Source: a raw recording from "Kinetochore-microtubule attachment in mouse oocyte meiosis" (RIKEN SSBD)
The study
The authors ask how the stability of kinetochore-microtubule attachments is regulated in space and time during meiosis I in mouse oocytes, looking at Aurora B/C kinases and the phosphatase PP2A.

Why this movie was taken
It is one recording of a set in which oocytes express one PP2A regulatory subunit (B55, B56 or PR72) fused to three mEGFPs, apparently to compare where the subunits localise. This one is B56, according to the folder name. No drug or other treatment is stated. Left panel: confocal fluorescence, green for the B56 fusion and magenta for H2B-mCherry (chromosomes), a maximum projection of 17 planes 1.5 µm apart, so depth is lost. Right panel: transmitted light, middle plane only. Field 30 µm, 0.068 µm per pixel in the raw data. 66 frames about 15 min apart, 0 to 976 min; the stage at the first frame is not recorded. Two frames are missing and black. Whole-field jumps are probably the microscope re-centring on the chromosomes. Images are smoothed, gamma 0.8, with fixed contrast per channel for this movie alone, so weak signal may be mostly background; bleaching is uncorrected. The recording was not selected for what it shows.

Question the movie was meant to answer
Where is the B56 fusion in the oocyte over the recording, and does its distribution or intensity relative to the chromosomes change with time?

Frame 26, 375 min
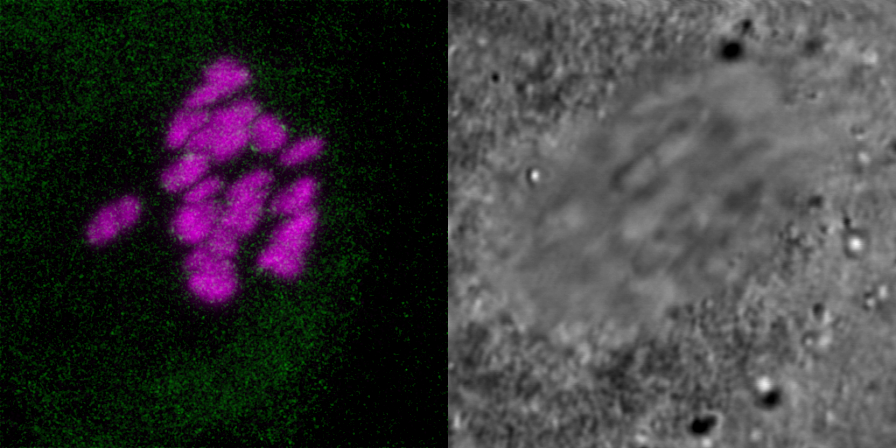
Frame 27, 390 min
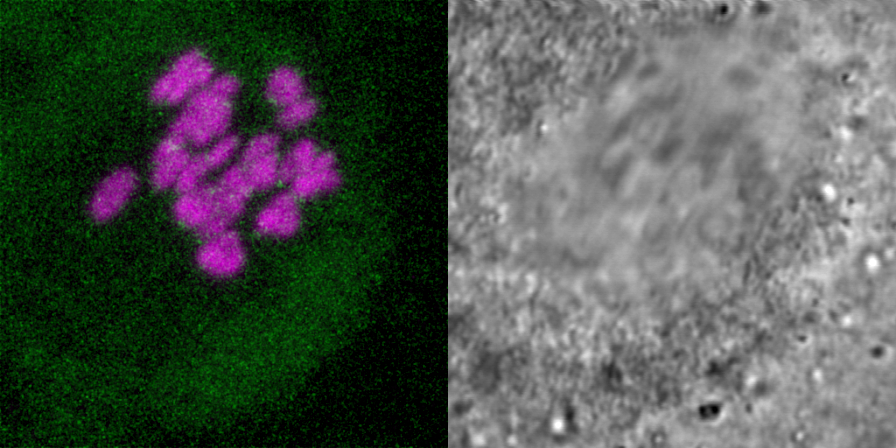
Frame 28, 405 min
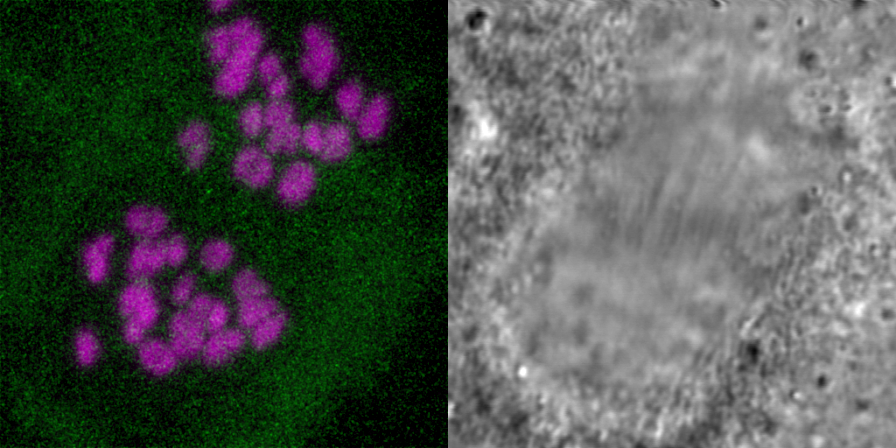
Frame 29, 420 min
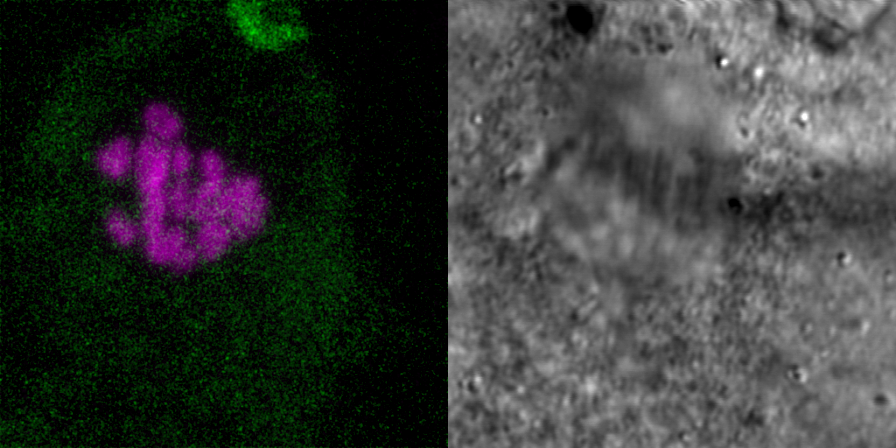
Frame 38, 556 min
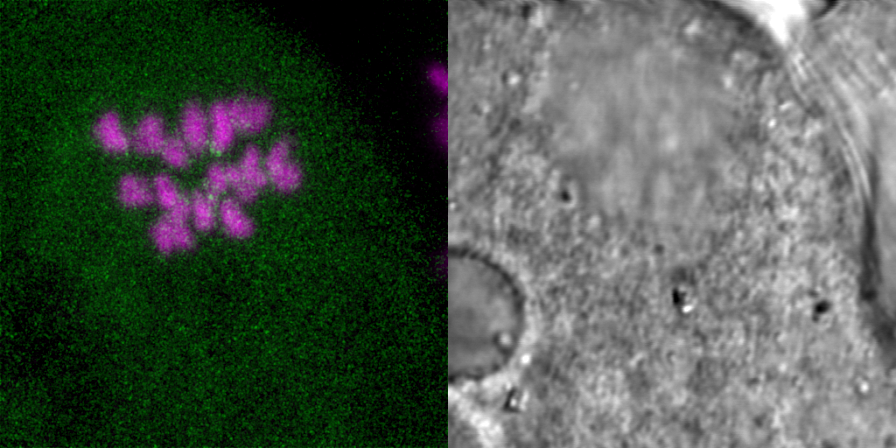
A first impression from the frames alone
B56 builds its brightest structure of the recording, probably a hollow midbody, within 15 min of anaphase I onset. At 405 min the interzone has no clear B56 enrichment and chromosome foci are already lost. By 420 min a B56 crescent far brighter than anything on chromosomes is present. At 435 min it is a hollow ring about 4 µm across, and at 496-526 min a compact bar at the cell boundary, so it lasts over an hour and a half. Loss from chromosomes followed by appearance between the sets resembles the relocation of the chromosomal passenger complex, which the background does not mention. It could reflect handover of PP2A-B56 to the division machinery (inference). Fresh recruitment from cytoplasm is equally possible, because the chromosome pool looks too small to supply it. Its assembly was not seen, and overexpression may exaggerate it.

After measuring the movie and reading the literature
Tagged B56 phosphatase subunit gathers at meiotic midbody
In three of four mouse eggs filmed, a tagged regulatory subunit (B56) of the phosphatase PP2A gathered into a bright compact body about 4-6 µm across at the boundary between egg and first polar body just after the chromosomes separated, and stayed there for two hours or more.

Limits first: no midbody marker or endogenous stain exists here, one of four B56 oocytes lacks the structure in view, and the B55 and PR72 controls are inadequate. What remains is a localisation of a tagged protein.

Before anaphase the fusion marks small foci on the bivalents. At 405 min the homologue sets are 14.7 µm apart, the foci have nearly gone and there is no B56 peak between them. By 420 min a bright, histone-free body lies at the nascent oocyte-polar body boundary. At 435 min it is a shallow ring about 4 µm across; by 526 min a bar of 4.4 x 1.9 µm. It is seen over about two hours, often cut by the field edge. It outshines all meiosis I foci, but MII chromosomes reach the same display ceiling and carry more total signal, so it cannot be called the brightest structure of this recording.

Two siblings repeat it. In L11 a plate of puncta lies between sets 25 µm apart, and the next frame shows one intense bar, followed for about 3.5 h. L13 shows a plate, then a weakly hollow body. So the compact body is in three of four B56 oocytes, the preceding plate in two, a hollow profile in two. L3 is against: both sets are in the field at frame 30, a pasted copy of the L10 body is recovered there, yet no real one is seen. It may lie outside the stack. The same pasting test shows B55's bright cytoplasm would hide an equally bright body (0 of 4 frames), while PR72 would reveal it (4 of 4) but the bridge is mostly out of its field. Specificity for B56 is therefore not claimed.

The best explanation is collection at the anaphase midzone and then in the meiotic midbody, whose place, timing and persistence match the MKLP1-marked midbody of mouse oocytes. Trapping of an overexpressed fusion is the main rival. Whether protein comes from chromosomes or cytoplasm is open: the projected pools are similar in L10 and unequal in L11, and projections do not conserve signal.

The behaviour has precedent. B56 orthologues occupy the central spindle in anaphase I of worm oocytes; in mitosis PP2A-B56 acts with KIF4A there, and a review proposes a kinetochore-to-KIF4A handover. Left as new is the mouse oocyte case and the hours-long body. The source paper could not be opened; its abstract is silent, but Figure S3A might show it.

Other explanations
(a) Overexpressed 3mEGFP fusion trapped in the midbody or narrow bridge, without meaning for endogenous B56: about 30%. For: no endogenous stain; L3 lacks it; controls too weak to exclude a tag effect. Against: the puncta form a midzone plate before the compact body in L11; B55 and PR72 with the same tag show no body in view.
(b) Control adequacy, tested in a check by adding the L10 frame-30 body to the other movies. B55: not recovered at the same absolute brightness in 0 of 4 frames, recovered in 3 of 4 only at the same ratio to cytoplasm; so B55 cannot exclude a body as bright as L10's. PR72: recovered in 4 of 4 frames, so it would be seen if in the field, but the field holds one chromosome set and the bridge is mostly outside it.
(c) L3: recovered in 4 of 4 frames at the same ratio and in 3 of 4 at the same brightness. At frame 30 both sets lie at opposite edges of the field and no compact body is between them. Either it is absent or outside the 25 µm stack; this lowers confidence. The detector's 23 hit frames in L3 are patchy bright cytoplasm scattered before and after anaphase, not one tracked body.
(d) Transfer from chromosomes as main source about 35%; recruitment from cytoplasm about 65%. Not separable here.
(e) Debris or autofluorescence: about 2%; timing and place recur in 3 oocytes.

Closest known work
NEAREST, PMC7787666 (opened; C. elegans oocytes): endogenously tagged B56 orthologues PPTR-1 and PPTR-2 occupy the central spindle in anaphase I of female meiosis, dependent on the BUB-1 LxxIxE motif. Same: B56, oocyte meiosis I, chromosomes then midzone. Differs: worm; in the passages read, PP2A scaffold signal disappears by late anaphase. Left as new: mouse oocyte, and a compact body at the polar-body boundary lasting 2 h or more.
PMC7108865 (opened): cites Bastos et al. 2014 for KIF4A-PP2A-B56 opposing Aurora B at the anaphase central spindle in mitosis; Bastos itself was not opened.
PMC12357305 (opened; review): suggests B56 is held at kinetochores until anaphase, then redirected to KIF4A; mitosis.
PMC10654508 (opened): mouse oocyte meiotic midbody with core, arms, ring and cap; MKLP1 goes from midzone to midbody and persists to MII. Same structure and time course; the passages returned do not mention PP2A.
PMC7072534 (opened; mouse oocyte PP2A-B56 review): no hit for midbody, midzone or central spindle.
PMC6398977 (opened; human B56 isoforms): only cites Bastos among hits.
PMC5432312 (B55alpha, mouse oocytes) and PMC10979585 (KIFC3, centromere to midbody, mouse oocytes): abstracts only.

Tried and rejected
H2B bleed-through: rejected, red in the body equals background. Debris: rejected on recurrence and timing in L11 and L13. 'Brightest of the recording': not decidable in L10. 'Chromosome pool too small': not supported in L10, favoured in L11. 'Hollow midbody' as a general shape: only 2 of 4, weak in one. B55 as a specificity control: rejected after the insertion test (0 of 4 at equal brightness). Automatic tracking misses the body where it touches polar-body chromatin (L11 frame 34) or leaves the field, so no kinetics are claimed. Could processing produce it? Maximum projection can overlay objects from different depths, so 'between the sets' and the ring are shown only in projection; gamma and clipping distort brightness ratios; sampling every 15 min hides assembly. None would create a histone-free body after anaphase at the same boundary in three oocytes.

